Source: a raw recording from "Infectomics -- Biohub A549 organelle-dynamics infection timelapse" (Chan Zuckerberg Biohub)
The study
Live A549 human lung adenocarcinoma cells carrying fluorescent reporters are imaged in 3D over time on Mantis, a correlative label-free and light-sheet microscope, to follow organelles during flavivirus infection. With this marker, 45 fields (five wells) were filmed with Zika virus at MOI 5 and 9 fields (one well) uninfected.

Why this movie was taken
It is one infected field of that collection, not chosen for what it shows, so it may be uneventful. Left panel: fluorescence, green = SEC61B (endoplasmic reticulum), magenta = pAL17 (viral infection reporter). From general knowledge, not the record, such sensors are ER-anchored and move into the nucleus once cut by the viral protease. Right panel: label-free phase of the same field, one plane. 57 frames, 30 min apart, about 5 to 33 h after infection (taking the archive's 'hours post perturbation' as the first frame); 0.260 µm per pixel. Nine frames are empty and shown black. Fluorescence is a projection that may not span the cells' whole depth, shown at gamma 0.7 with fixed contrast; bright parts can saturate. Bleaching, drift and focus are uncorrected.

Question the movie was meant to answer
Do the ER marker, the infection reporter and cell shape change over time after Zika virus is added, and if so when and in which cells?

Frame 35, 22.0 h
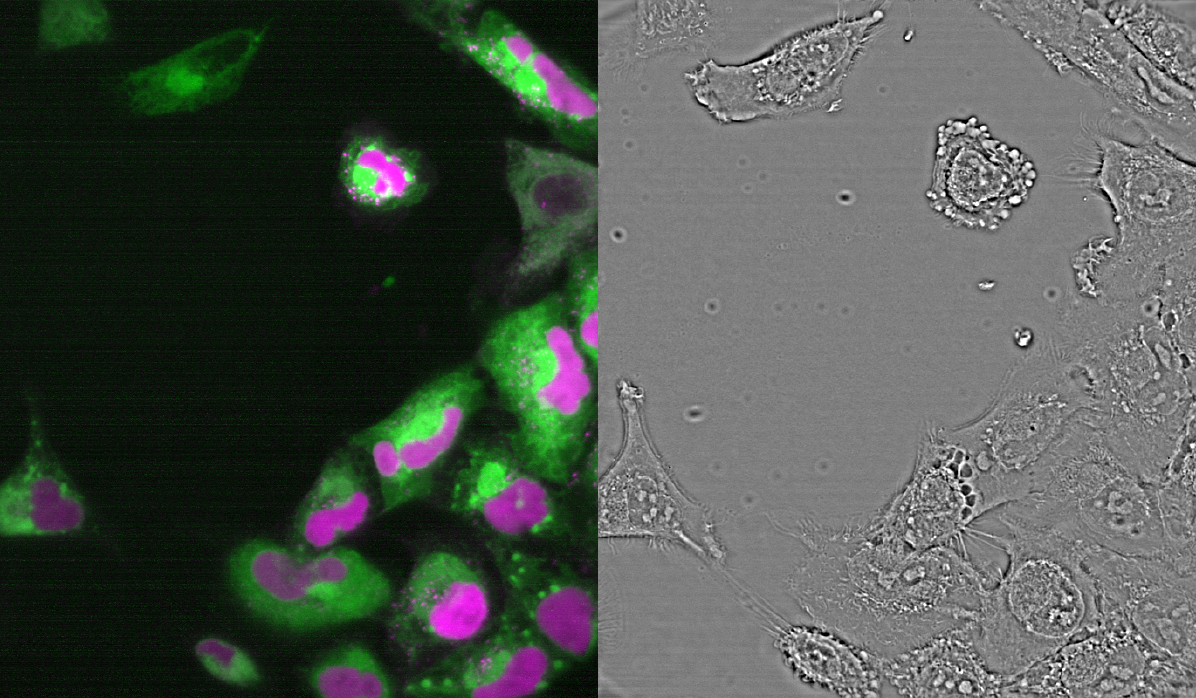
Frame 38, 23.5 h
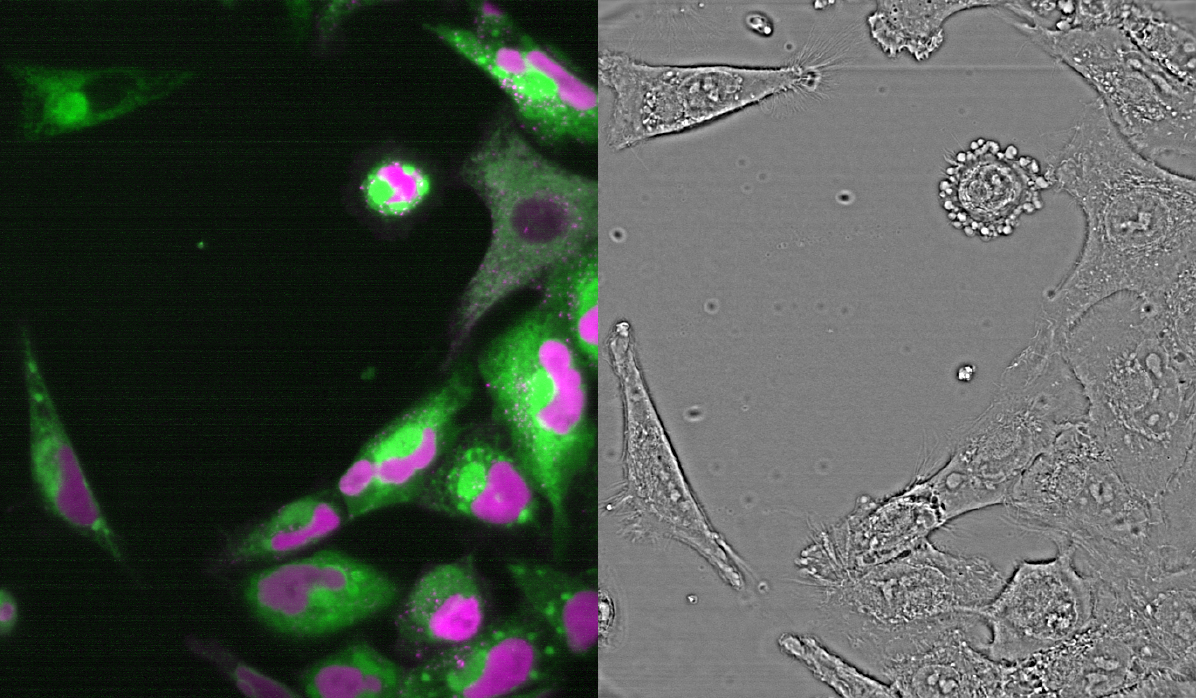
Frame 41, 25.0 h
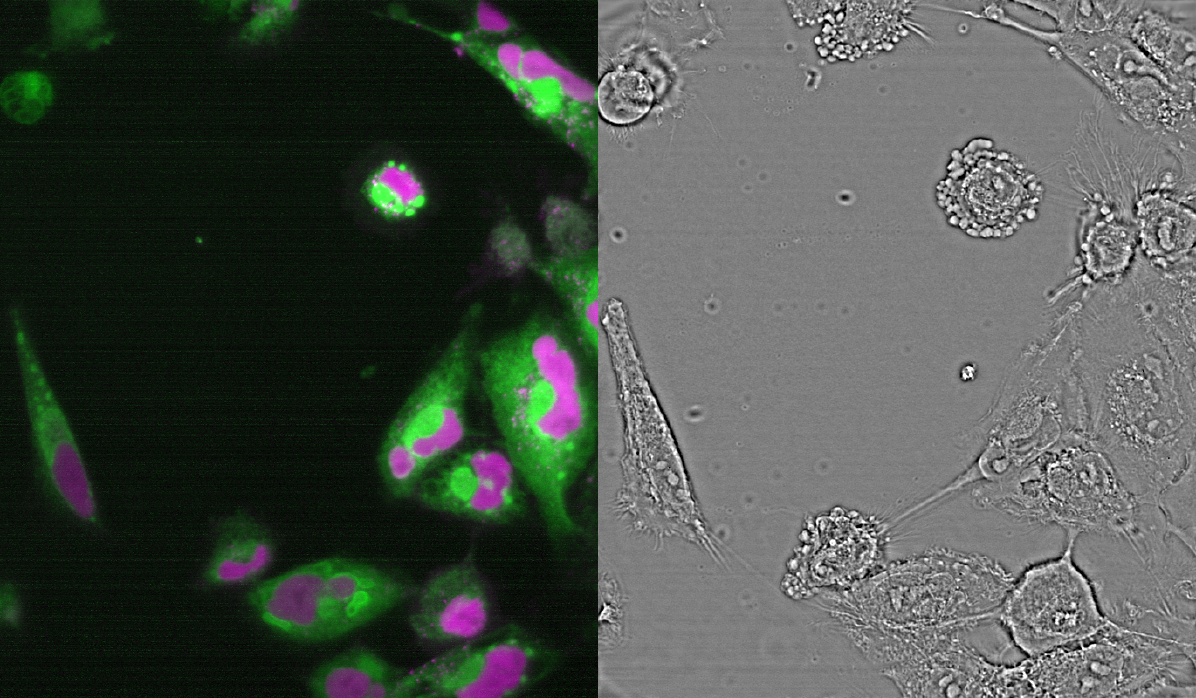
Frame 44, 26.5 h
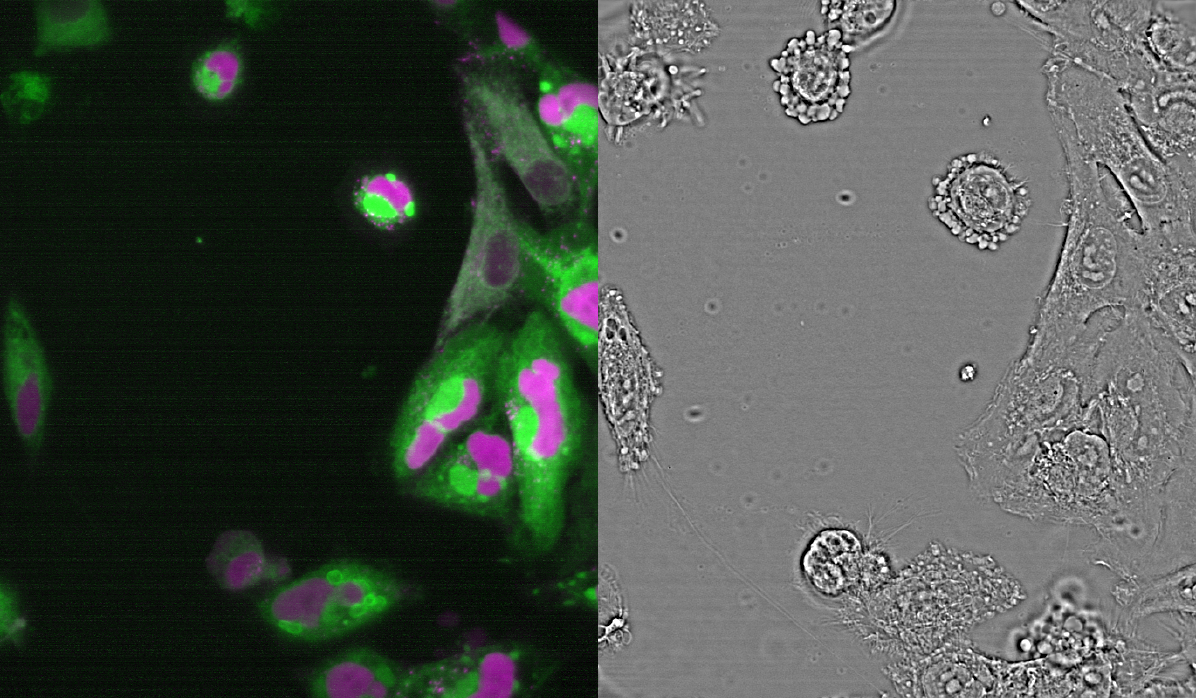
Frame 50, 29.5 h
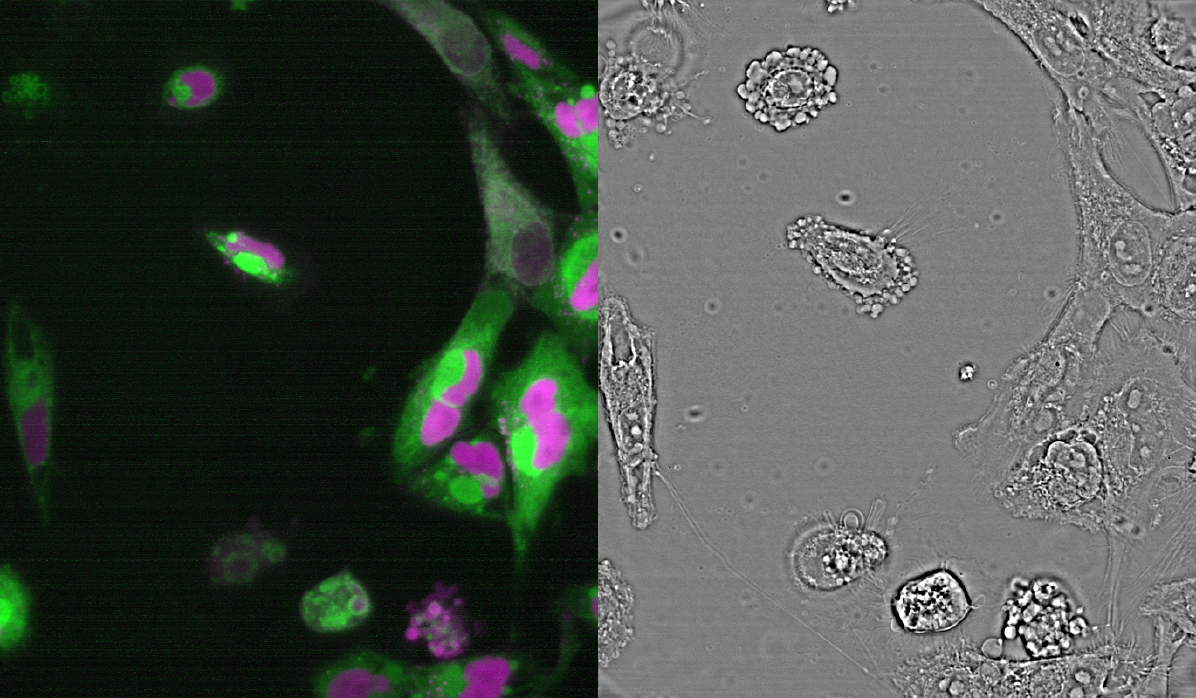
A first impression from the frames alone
An interphase nucleus is almost cut in two: a small bud becomes a lobe of similar size, with a SEC61B-positive septum between them. Seen: a small round bud at 20.5-22 h enlarges until, by about 26.5-28 h, the two pAL17-filled lobes are comparable in size. A narrow SEC61B line then lies between them to 33 h. The cell does not divide or die. Both lobes keep similar reporter brightness, so both have a working import barrier. Inference: nuclear content moved through the neck, or the neck shifted along the nucleus, and a sheet of ER or outer envelope now nearly or fully separates the lobes. The notes settled only that a neck remained up to 23.5 h. Nuclear splitting without mitosis, beside an ER mass, would be an unusual outcome of ER remodelling.

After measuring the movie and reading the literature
One nucleus becomes two lobes; separation unproven
In one Zika-infected cell a small bud on the nucleus became a lobe as large as the rest, beside a dense clump of endoplasmic reticulum, but these flattened images cannot show whether the two lobes are still joined or whether infection caused it.

The tests that would settle this could not be run: no z-stack, bleaching, DNA or lamin label is available, and lobed nuclei were not counted across infected and uninfected fields. What follows is one cell, with one selected cell from each of three other infected wells.

What is seen. A bud appeared on an interphase nucleus at 20.5-21 h, held about a sixth of projected nuclear area at 21 h, a third by 23-24 h and half by 26.5 h, and stayed near half to 33 h. A SEC61B line lay at the waist, at 2.0-3.1 times the level in the lobes. The cell did not divide or die. A nucleolus-like body is visible in the bud in phase. The first reader's description of growth to equal lobes is right, although total area varied from 171 to 129 µm², so tilt, focus or contraction also matter.

How it grew is only partly resolved. The upper nuclear end withdrew by about 4 µm relative to the ER mass, while the waist moved about 4 µm towards the mass and then settled near its lower tip. Passage of nuclear material and a shifting waist both fit, as the first reader allowed. A push by the mass is untested.

Whether the lobes separated is undecided. In 14 of 14 late frames some line across the waist keeps at least 0.85 of lobe brightness, which suggests a bridge. Yet in 8 of 14 the deepest dip is as low as between two touching separate nuclei, and it is deepest at the end. Overlap in projection and smoothing could create the apparent bridge; a fold could create the apparent septum. Equal reporter in the lobes cannot decide.

Whether infection matters is also undecided. The same cell had a line crossing its nucleus at 5-6 h, before reporter entry, and then a smooth one. Uninfected nuclei are also indented or crossed in 2 of 2 movies from one well, although the clearest pair had just divided. Infected wells B4, A3 and B2 each gave one two-lobed interphase nucleus, chosen for resemblance: B4 came apart in projection, A3 relaxed, B2 kept a waist between ER masses.

The nearest paper opened, PMC10754076, shows ZIKV-driven ER convergence beside the nucleus; its returned passages do not describe this nuclear change. What remains new is a single-cell time course, for which I put a continuous remodelled nucleus at about 60% and fission at about 20%.

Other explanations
1. Complete or nearly complete fission, about 20%. For: 8 of 14 late frames reach control depth; persistent green line. Against: brighter lines across part of the waist in 14 of 14, and no steady narrowing; both limited by projection and smoothing.
2. Mainly tilt or rotation in projection, about 12%. For: total area and summed signal vary (133-171 µm², 940-1404); jumps at 41-43. Against: the share stays near half for 14 frames.
3. Bud growth by swelling, about 5%. For: distal area rises from 27 to 73 µm². Against: proximal area falls from 144 to 77, total does not rise.
4. Post-mitotic reassembly, under 3%: no mitosis in frames 29-57.
Separate question, cause: ordinary A549 lobulation, independent of virus, is not excluded. The clearest uninfected pair had just divided, so it is an imperfect control. Infected nuclei beside compact masses were seen, without rates.

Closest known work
PMC10754076 (opened, passages only), the nearest: in living cells ZIKV-driven ER clusters grow, merge and converge beside the nucleus. Same: compact perinuclear ER mass. Differs: the passages returned for nucleus, deform and indent describe no nuclear bud or waist. Left as new: the bud-to-equal-lobe time course in one cell.
PMC9640912 (opened, passages): ER-anchored flavivirus protease reporter entering the nucleus, with ER marker. Same: reporter logic. Differs: dengue; no lobing in the passages returned.
Not opened, title/abstract only: PMC13517270 and PMC5915449 (perinuclear ZIKV compartments); PMC516025 (cytoskeleton and lobulated HL-60 nuclei); PMC12863304 (paclitaxel, interphase nuclear aberrations); PMC9377710 (bilobed nuclei in Xenopus extract). These show interphase lobing in other settings; details unverified.

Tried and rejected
- Minimum-section split often cut the nuclear tip; replaced by a green-peak and waist score, which still failed at 32, 33 and 35.
- Hand-placed profiles scattered (main 0.53-0.93; separate-nuclei control 0.41-0.71), so the waist was searched by angle and scanned. The result conflicts: bright lines and deep dips coexist.
- My first draft said the waist stayed fixed to the mass and that the near-cut was unsupported. Both withdrawn: the waist moved until about frame 42, and late dips overlap the control.
- Projection: overlapping lobes can fake a bridge; a fold above or below can fake a septum; tilt can change area shares. No frame averaging was used. Gamma was inverted. Only frame 9 is black in this file.

